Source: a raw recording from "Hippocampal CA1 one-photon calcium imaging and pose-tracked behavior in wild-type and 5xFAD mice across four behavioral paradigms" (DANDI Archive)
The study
The authors imaged dorsal CA1 of freely moving mice through a GRIN lens with a head-mounted miniscope, in three open-field paradigms and a contextual fear task. The collection is meant for asking how CA1 cells represent place, movement, objects and context across days, genotypes and treatments.

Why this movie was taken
It is one recording of many, not chosen for what it shows. Wild-type male H33, 8 months old, explores a 44 x 44 cm arena with four fixed objects, day 1 of 4; no drug is listed. GCaMP6s brightens as calcium rises in active neurons. Left: fluorescence, fixed contrast. Right: local dF/F above each pixel's 30th percentile, diffuse background removed, black 0 to white +77.4%; field-wide changes show only on the left. The clip runs 0-59.43 s (178 frames, about 0.33 s each, 10 raw frames averaged), starting 33 s into the session. Pixels are 2.53 µm. Rigid motion correction was applied; bleaching was not corrected. Behaviour is not visible. Scored: at object 2 11.1-12.3 and 14.7-15.5 s; rearing 43.8-45.5 s; mostly in a corner 11.9-25.0 and 30.3-49.1 s; mean speed 1-4 cm/s until 48 s, then 2-7 cm/s.

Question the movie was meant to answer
Which CA1 cells change in fluorescence, when and where in the field, and does this relate to the mouse's position, movement or object visits?

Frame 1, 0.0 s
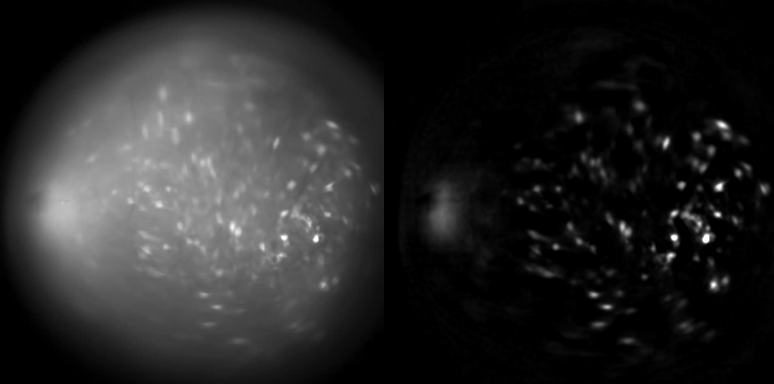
The film shows dorsal CA1 of a freely moving mouse. Its pyramidal neurons lie in a thin cell layer and receive input from CA3 and entorhinal cortex, while local interneurons limit how many fire together. In other work, many of these cells act as place cells, firing bursts when the animal crosses a particular location, and objects, speed and pauses can also shape their activity. Each burst lets calcium in through voltage-gated channels. GCaMP6s brightens within a few hundred milliseconds and fades over a second or more, so a bright soma reports recent firing rather than single spikes. The recording asks which cells become active as this mouse meets the arena and its objects.

At the start, many cells already stand above their own local baseline: dozens of compact, soma-sized spots spread over the centre and the side opposite the broad glow, with a few, including two in the dense cluster, far brighter than the rest. This could be the tail of a shared population event, or many independent transients overlapping; unbleached indicator may add a little. One frame cannot separate these. The broad glow has no cell outline and is probably out-of-focus tissue or neuropil. The cells' stretched shapes toward the margin are probably lens aberration. No object visit is scored yet.

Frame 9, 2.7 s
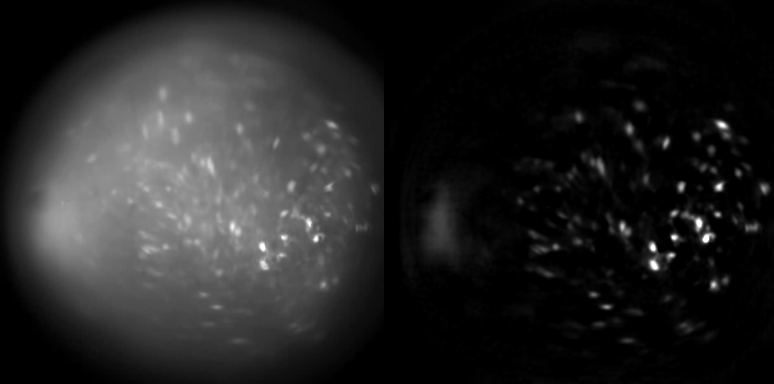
Activity in the CA1 population is passing from one set of cells to another rather than rising or falling as a whole. Two neighbouring somata beside the dense cluster go from weak to among the brightest in the field: one climbs from about 1.3 s, and the second catches up by 2.4 s. Cells within the cluster had already brightened by about 1 s, while one of its two initially brightest cells decays. A smaller central group brightens near the end, and many other cells toward the glow fade.

The staggered onsets argue for separate bursts, probably shaped by each cell's own inputs and inhibition, rather than one synchronous discharge. Rises lasting around a second suggest repeated spiking. In other work, neighbouring CA1 cells often code unrelated places, so this pair's adjacency need not mean shared tuning.

The broad glow weakens steadily, which fits decaying neuropil calcium from a shared event before the clip, though bleaching or a focus shift could contribute. No object visit is scored, so these bursts cannot be tied to one.

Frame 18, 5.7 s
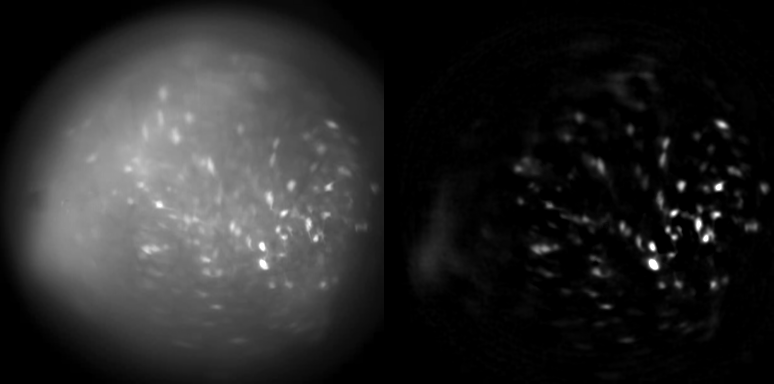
The active set of CA1 cells keeps changing while a few cells sustain their activity, and fluorescence across the field now rises by about 8% as the mouse speeds up to about 4 cm/s and crosses the centre of the arena. The bright neighbouring pair stays high for the whole interval, and its lower member brightens further by about 3.7 s. Slow GCaMP6s decay alone would not produce that rise, so this cell probably kept spiking.

New cells join in steps. A soma on the glow-facing side of the field brightens by 3.7 s and stays high. Around 4.0-4.7 s, two elongated somata between the centre and the dense cluster switch on, along with cells below the centre. Meanwhile the central group that rose near 2.7 s levels off, and several cells near the lower margin fade. This turnover fits sparse firing under local inhibition, with each burst probably set by that cell's inputs; place or movement tuning is possible but untestable here.

The broad glow shifts along the margin as it weakens while the rest of the field brightens, so simple decay or bleaching now looks insufficient; neuropil activity during movement or a tissue or focus shift could contribute. No object visit is scored yet.

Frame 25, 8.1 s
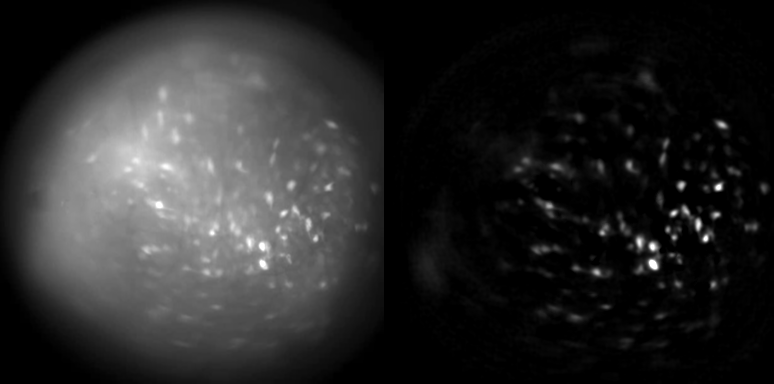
The CA1 population keeps handing activity on, and new recruitment now includes the glow-facing side. There, an elongated soma starts to rise by about 6.7 s and is bright by 7.4 s, joined by a soma nearer the upper centre. A small, compact cell toward the centre climbs from about 6.4 s, and a cell beside the persistently bright pair strengthens by 7.7 s. The two elongated somata recruited near 4.0-4.7 s fade, consistent with bursts that ended and calcium being cleared.

Diffuse fluorescence keeps rising nearly everywhere except at the marginal glow. Since 2.7 s it has gained roughly 10-20% over the centre and most edges, most strongly around the glow-facing somata, while the mouse moves at about 4 cm/s. Bleaching cannot cause a rise, and nearby somata stay sharp, making a large focus shift less likely. Movement-related input to neuropil or out-of-focus cells probably contributes, though tissue movement could too. The compact cells do not all brighten with it, so it is not simply the sum of the visible somata. No object visit is scored, so what drove the new bursts remains unknown.

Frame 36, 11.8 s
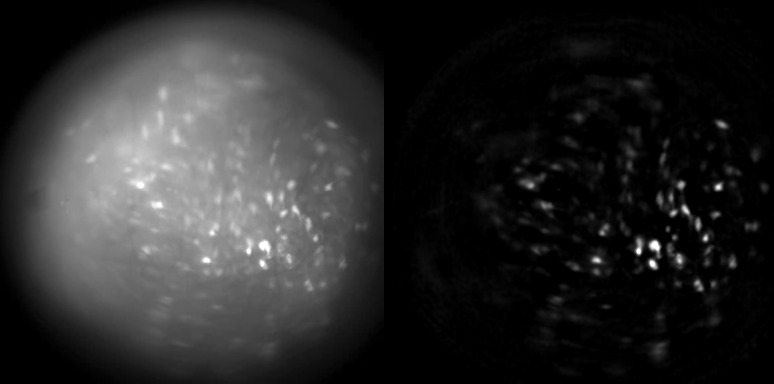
The CA1 population is handing activity on as the mouse passes through a corner and reaches object 2, but the new bursts begin before the scored visit at 11.1 s. Within the persistently bright pair, the upper cell holds at the top of the display range while its lower partner fades from about 10 s. Their separate courses argue against a shared drive. The soma beside them rises by 9.4 s and then weakens slowly.

From about 10.1 s, a cell toward the centre switches on just above one that is fading, and is bright by 11.1 s. A cell on the pair's other side and a small group below the dense cluster climb over the same period. Starting about a second early, while the mouse is scored in a corner, they may code the approach path, movement or nearby place rather than object contact, though one visit cannot separate these, or chance.

On the glow-facing side, another soma becomes the brightest there as the long-active one dims. A new blurred patch grows near the lower margin. In the last third of a second, fluorescence across almost the whole field steps up by about 3%, during the visit but too evenly to belong to particular cells.

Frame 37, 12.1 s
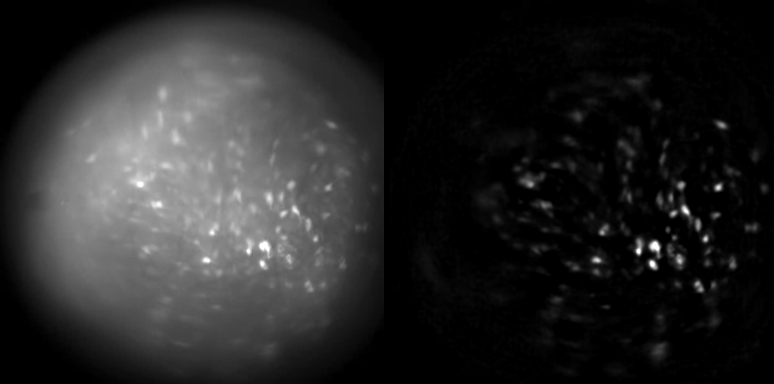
Fluorescence over the whole CA1 field drops by about 6% in this third of a second, undoing a smaller step up just before it, while the pattern of active somata barely changes. The fall reaches centre and margins alike, near the end of the first visit to object 2 as the mouse is scored in a corner. It is steeper than the several-second fades of individual somata seen so far, so calcium clearance in those cells cannot explain it. A head movement that shifts the tissue or changes light collection could, perhaps with a short neuropil transient; one sudden step does not identify the cause or link it to the object.

The bright pair, the soma beside it and the leading glow-facing soma all stay sharp and in place. Their persistence fits slow GCaMP6s decay, with or without continued spiking, so it does not show that these cells are firing at the object. No new group of cells clearly switches on, so there is no sign here of a somatic population response to the object or the corner.

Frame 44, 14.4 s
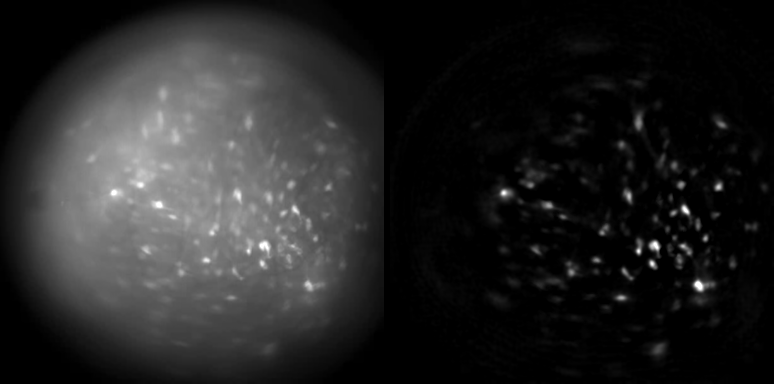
The CA1 population recruits new cells while the mouse sits in a corner between its two scored visits to object 2. At the glow-facing edge, a previously weak soma appears by 12.8 s and becomes the brightest there by 13.8 s. In the small group below the dense cluster, one soma already rising during the first visit intensifies by 13.4 s and keeps climbing, probably through continued spiking. A central soma strengthens over the same period, and a cell lower in the field brightens from about 13.8 s. Meanwhile, the pair's upper cell stays bright as its lower partner and the soma toward the centre dim.

These widely separated cells rise before the second visit begins at 14.7 s, so that visit cannot have started their bursts. A delayed response to the first visit, which ended at 12.3 s, remains possible, as do corner position, small movements or internally generated activity.

An elongated body in the upper centre also brightens, with a faint thread trailing from it, possibly a neurite. The diffuse fluorescence falls further while somata look crisper, which fits less neuropil calcium, a slight focus change, or both.

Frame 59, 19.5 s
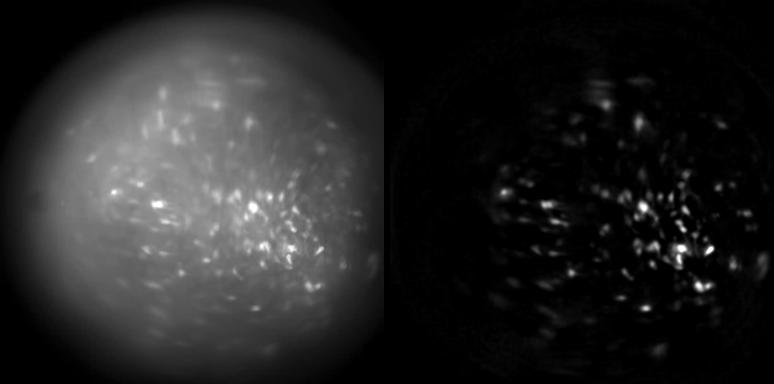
The CA1 population adds few new cells during the second object 2 visit (14.7-15.5 s), then recruits several strong ones while the mouse remains in the corner. One soma in the dense cluster strengthens by 16.1 s. From 16.8 to 18.8 s its neighbours follow, and two become among the brightest in the field. Between the cluster and the centre, a patch that is hazy at 17.8 s resolves into a very bright soma by 19.5 s, with smaller cells rising around it. Two elongated glow-facing somata also switch on by 17.8-18.8 s, so the recruitment is not purely local; the newly active cells lie about as far apart as any random set of active cells would, and the cluster looks prominent partly because its cells are packed closely.

The persistently bright pair's upper cell and the glow-facing edge soma meanwhile dim, arguing against a field-wide focus change. Onsets spread over about three seconds do not fit one brief synchronous discharge; shared input or several overlapping bursts are possible. Because recruitment mostly follows the visit, corner position, small movements or internally generated activity are as plausible as a delayed object response.

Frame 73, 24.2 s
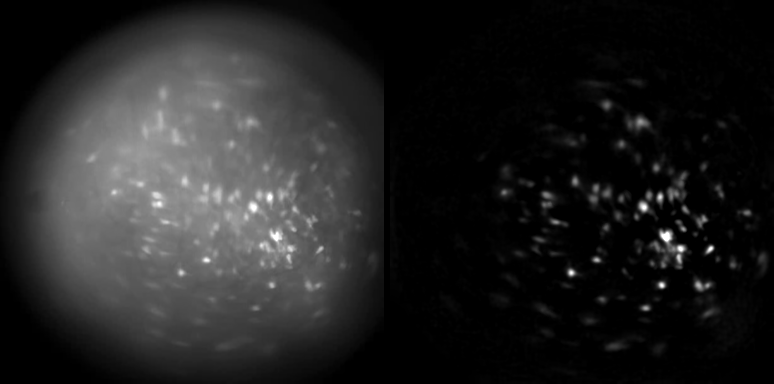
The CA1 population keeps turning over while the mouse stays in the corner, so a fixed corner location alone cannot explain which cells fire. Two adjoining somata at the central edge of the dense cluster appear by 21.2 s, merge into one bright shape by 22.5 s and are among the brightest in the field at 23.5 s. A climb over about two seconds suggests repeated spiking; their contact leaves open shared input or optical mixing of their signals.

A soma below the cluster rises from about 20.1 s and stays bright. Two lower-central cells also rise, but one peaks near 21.2 s and then fades, while the other holds. Above the centre, several somata strengthen by 21.8-23.5 s, some with thin trailing processes, probably dendrites.

The cluster cells recruited earlier dim gradually, as does the glow-facing edge soma, fitting ended bursts and calcium clearance. The very bright soma near the centre still sits at the top of the display range, so whether it keeps spiking cannot be judged; the earlier bright pair took several seconds to fade by half, so slow decay from one strong burst would also keep it bright. Small movements, heading or internally generated sequences could drive this handover; no object visit is scored.

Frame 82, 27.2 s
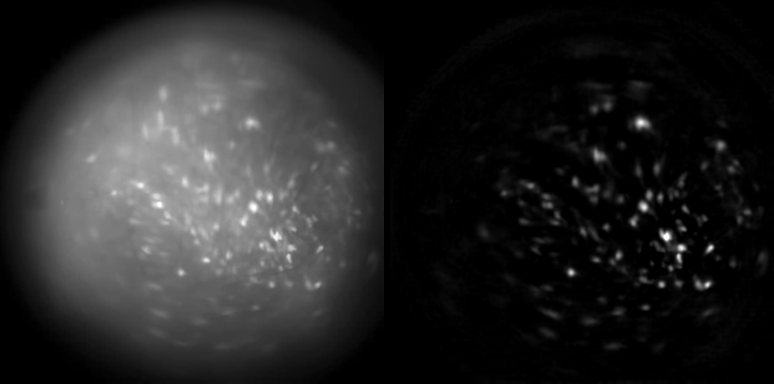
Fluorescence rises across the whole CA1 field by about 9% just after the scored corner stay ends at 25.0 s, as the mouse moves along the wall and its speed briefly increases. The area covered by strongly active somata shrinks at first, because the earlier bursts are fading, so the diffuse rise is not simply the sum of the visible cells. Faint thread-like processes appear from about 25.5 s, below the dense cluster and toward the glow-facing side, probably dendrites or axons filling with calcium, though their parent cells cannot be traced.

From about 26.2 s several scattered somata begin to rise within a second: one above the centre, one beside the long-bright central soma, and one near the margin beyond the cluster that is still climbing at 27.2 s. A band running from the glow-facing cells to below the cluster brightens too. About a dozen onsets in one second is high for this recording, but independent cells would produce as many by chance, so shared input is possible rather than shown. Sharp-wave ripples, known from pauses, fit less well now that the mouse has started to move.

The brightest cluster somata stay sharp and in place, so a large focus shift is unlikely, but a small one could expose some processes. The soma below the cluster and one lower-central cell fade, consistent with ended bursts.

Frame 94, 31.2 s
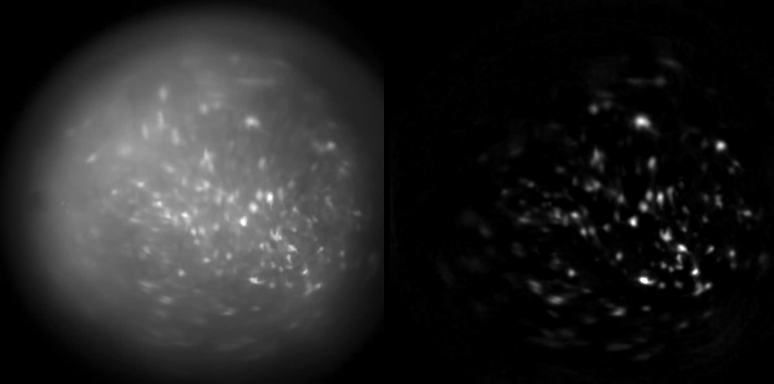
The field-wide rise in CA1 crests at about 27.9 s and then falls, leaving separate bursts, while the mouse is outside the corner before it re-enters at 30.3 s. The first part of the fall, about 5% in 0.7 s, is faster than the several-second fades of the somata, so neuropil clearance alone may not explain it and a movement-related optical change could contribute; the later decline is gradual.

Individual cells then diverge. The soma just below the long-bright central one climbs by 28.5 s and overtakes it, then declines slowly, as expected once a burst ends. The soma near the margin beyond the cluster peaks at about 28.9 s and follows the same slow course. The band running from the glow-facing cells strengthens at 28.5-29.2 s, led by one soma, then fades. At the cluster's edge a soma starts to rise at about 28.9 s, and below the cluster another begins at 29.2 s and is very bright by 29.9 s, while the cluster's brightest cell dims.

The cluster-edge cell starts while the mouse is by the wall and the cell below it as the mouse enters the centre zone (29.2-30.2 s), so being in the corner cannot have started either burst; place or movement could have. No object visit is scored.

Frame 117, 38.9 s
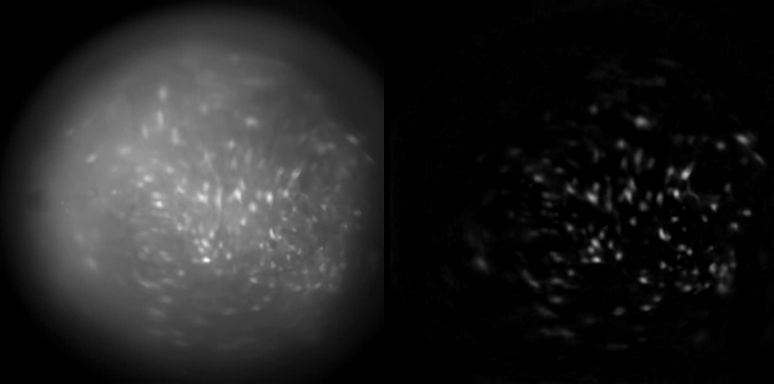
Activity in the CA1 population ebbs while the mouse stays nearly still in a corner, as strong bursts from earlier fade and the new ones are mostly weaker; by 38.9 s fewer somata stand strongly above baseline than at any earlier point. Within this decline, activity passes from the dense cluster to new local groups, so corner occupancy again cannot by itself explain which cells fire. One soma on the glow-facing side of the cluster brightens by 32.6 s. Neighbours join by 33.9 s, forming a tight knot of active somata that holds until about 37.6 s, then weakens. This staggered recruitment suggests repeated spiking, perhaps from shared input, though overlapping fluorescence may exaggerate the grouping. Meanwhile the soma below the cluster, its edge soma and the one that had overtaken the long-bright central cell decline over several seconds, as expected when bursts end and calcium is cleared.

Above the cluster, a soma peaks near 36.3 s. By 37.6 s a neighbour has brightened with a tapering process, joined by curved threads below at 38.9 s. These are probably calcium-filled dendrites; whether the cell is pyramidal or an interneuron is unclear. More threads and a hazy patch beyond the cluster leave a small focus shift possible.

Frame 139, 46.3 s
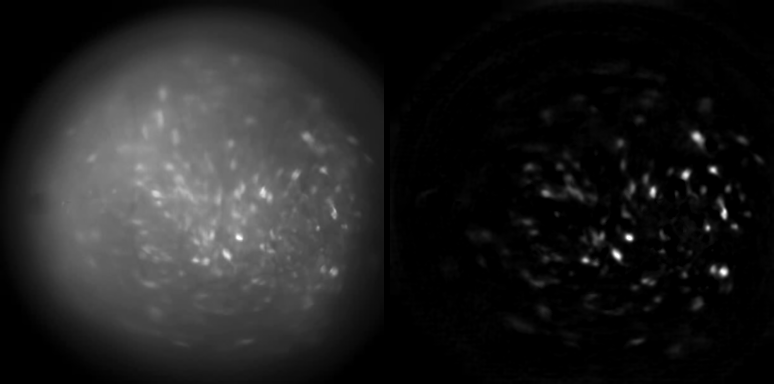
The CA1 population recovers from its low point, first on the side beyond the cluster and then, around the scored rearing (43.8-45.5 s), through a series of strong separate bursts. By 40.3 s the hazy patch beyond the cluster resolves into two adjoining somata, and elongated central bodies brighten. Diffuse fluorescence rises clearly only near those two somata, so this is local rather than a field-wide event. The central bodies and one of the two somata then fade, while the other stays bright through continued spiking or slow decay.

Near the earlier glow-facing knot, one soma flares from about 43.0 s and is near its peak by 43.7 s, so rearing cannot have started its burst, though preparatory movement might have contributed. Its neighbour, active but fading since 42 s, rises steeply from about 44.0 s, just after the rear begins. Within the same second a soma above the cluster switches on, the soma with the tapering process bursts again, and a central soma and an elongated margin cell begin to climb; the last two are still strengthening at 46.3 s, after the rear.

Several strong onsets therefore follow rear onset closely, but new bursts start at about the usual overall rate, and one rear cannot establish tuning. Many small cluster cells fade as others sharpen, so head movement may also have shifted focus slightly.

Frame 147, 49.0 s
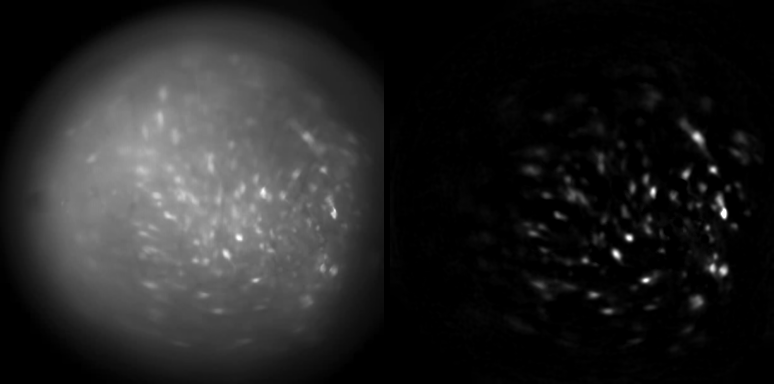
The CA1 population recruits another scattered set of cells while the mouse is still in the corner, mostly before its speed picks up at about 48 s. On the glow-facing side, an elongated soma appears by 47.3 s and is clearly bright by 48.0 s. An upper-central body emerges by 47.7 s and strengthens by 48.7 s. Below the centre, a soma switches on near 48.0 s and keeps climbing, with smaller neighbours brightening beside it. The first of these onsets cannot result from the faster movement, though preparation or small turns could contribute. Diffuse fluorescence also starts to climb at about 47 s and is up by roughly 9% at 49.0 s.

Meanwhile, a lower-central pair of small somata dims, fitting ended bursts, and the two bright central cells fade slowly but remain prominent. The margin cell strengthens again, probably through renewed spiking.

Above the cluster, the soma with the tapering process now shows signal along a longer line through its body. Calcium filling its dendrites is plausible, but a slight focus change could also expose them; the still-sharp central somata argue against a large shift.

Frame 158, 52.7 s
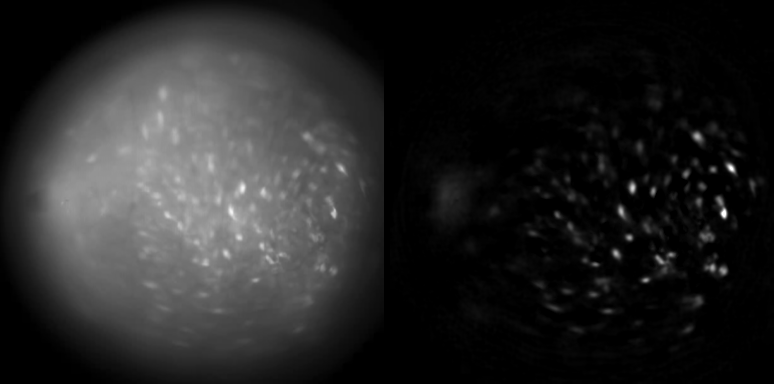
The CA1 population hands activity to new cells as the mouse leaves the corner at 49.1 s, runs along the wall at about 6 cm/s and reaches a corner again at 52.2 s. A central soma beside an already bright one strengthens by 49.7 s and overtakes it as the neighbour dims, so these adjacent cells again follow separate courses. Beyond the cluster, an elongated margin soma emerges around 50-51 s and is among the brightest by 52.7 s. Another central soma rises only between 52.0 and 52.7 s, as the mouse enters the corner. New locations or running could drive these bursts, but their spread over three seconds argues against one shared movement signal.

Between the centre and the cluster, a tangle of short, branched elements lights up from 51.4 s, probably dendrites or tightly packed small somata filling with calcium. The two persistent central cells, the cell below them and the soma with the tapering process fade, consistent with calcium clearance.

Diffuse fluorescence keeps climbing during the run, with a hazy patch growing at the glow-side margin from 51.0 s. Strongly active somata meanwhile become fewer, so the diffuse rise does not come from them; neuropil or out-of-focus activity, or tissue movement during running, could produce it.

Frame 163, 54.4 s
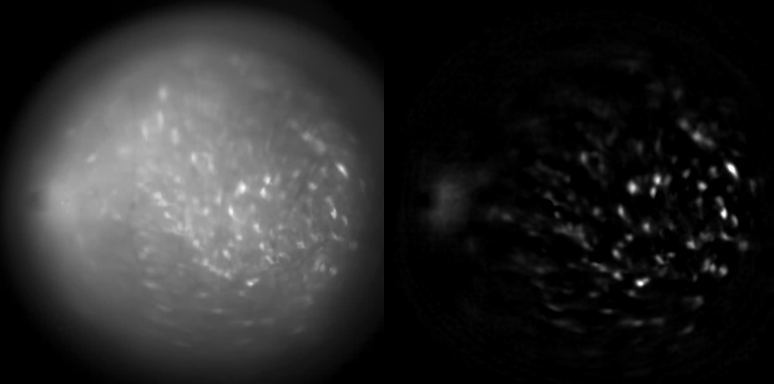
The CA1 population recruits a few more cells as the mouse leaves the corner at 53.5 s and runs along the wall, while diffuse fluorescence climbs by a further 8% or so. In the centre, a soma beside the persistently bright one climbs from 53.1-53.4 s and is among the brightest there by 54.1 s, while an elongated neighbour dims. Below the dense tangle, a soma rises from about 53.7 s and is the brightest in that area by 54.4 s, suggesting a fresh burst. The first burst starts while the mouse is still scored in the corner, so leaving it cannot be its trigger. An upper-central body also strengthens. The tangle itself fades, consistent with calcium clearance.

The diffuse rise is widespread and strongest at the glow-side margin, which fits movement-related neuropil or out-of-focus activity. From about 53.4 s, thread-like lines sharpen between the glow-facing cells and the lower centre, and a thin dark line, probably a small vessel, emerges near the cluster. A vessel carries no GCaMP6s signal, so its appearance suggests a small focus or tissue shift there and weakens the reading of the threads, and of the earlier tangle, as purely calcium-filled dendrites. Steady somata on the glow-facing half keep their contrast, so any shift is small or local. No object visit is scored.

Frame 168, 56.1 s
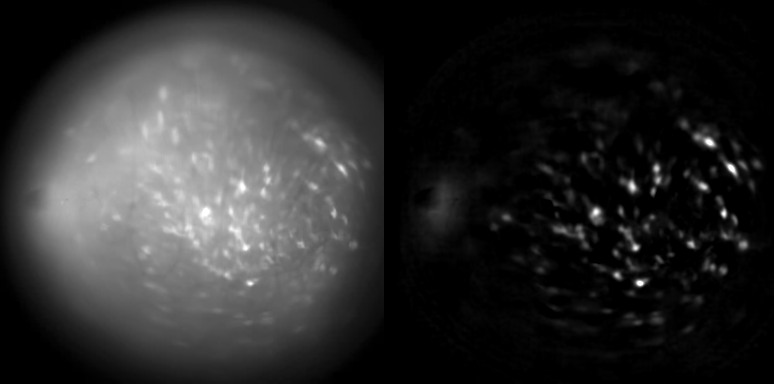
Fluorescence across the CA1 field reaches its highest level so far as the mouse runs along the wall at about 7 cm/s, and several cells burst on top of it. The diffuse signal has risen everywhere since the run began, by roughly 15-20% on average, and most at the glow-side margin, where the broad glow seen at the start is close to its original strength. Bleaching cannot do this; movement-related input to neuropil is a good candidate, with tissue movement or non-neuronal calcium as alternatives.

On the glow-facing side of the centre, a weak soma climbs from about 54.7 s, is bright by 55.4 s and then strengthens to 56.1 s. This rise fits a spike burst reported by GCaMP6s. A dimmer rounded body touching it brightens too, perhaps a second cell or the same soma's out-of-focus part. Near the upper margin, an elongated soma strengthens over the same period, while its already bright neighbour dims slightly. Between the centre and the soma below the tangle, a narrow branched shape appears by 55.1 s and keeps strengthening, probably a dendrite or adjoining small somata.

The near-coincident onsets could reflect shared input during movement, new locations or chance. Fine dark lines stay sharp near the cluster, so a small tissue shift could account for some of the weaker changes, but less easily for the strong, localised rises. No object visit is scored.

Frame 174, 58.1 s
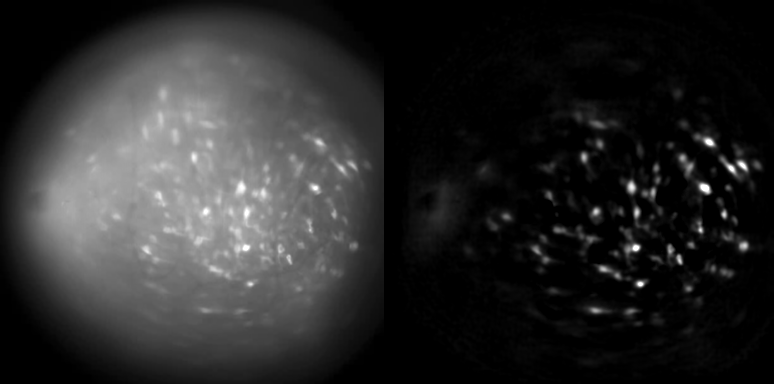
The CA1 population now has more somata strongly above baseline than at any earlier point, even as the diffuse signal falls and the mouse slows to about 2 cm/s, reaching a corner at 58.0 s. Diffuse fluorescence peaks at 56.4 s and drops by about 6% within 0.7 s, then more slowly. Somatic and diffuse signals therefore part company, which fits neuropil or tissue effects following movement while individual cells follow their own bursts and slow decay.

The glow-facing soma that had just burst dims steadily from 56.4 s, and the rounded body touching it fades too. This parallel course fits one cell's out-of-focus part, although two cells sharing input remain possible. Toward the cluster, an already active soma climbs sharply by 56.7-57.1 s and stays high, suggesting renewed spiking. The bright soma above the lower-central one also strengthens by 57.1 s as the latter weakens, and a small body below the centre brightens. Two touching small bodies emerge at 56.7 s and strengthen through 57.8 s; a nearby one peaks around 57.1-57.4 s, then fades.

These unequal time courses favour separate bursts over one shared movement signal, though place or running could contribute to each. Streaks and a sharp-edged dark line also appear near the cluster, so a small tissue shift could explain the weaker changes.

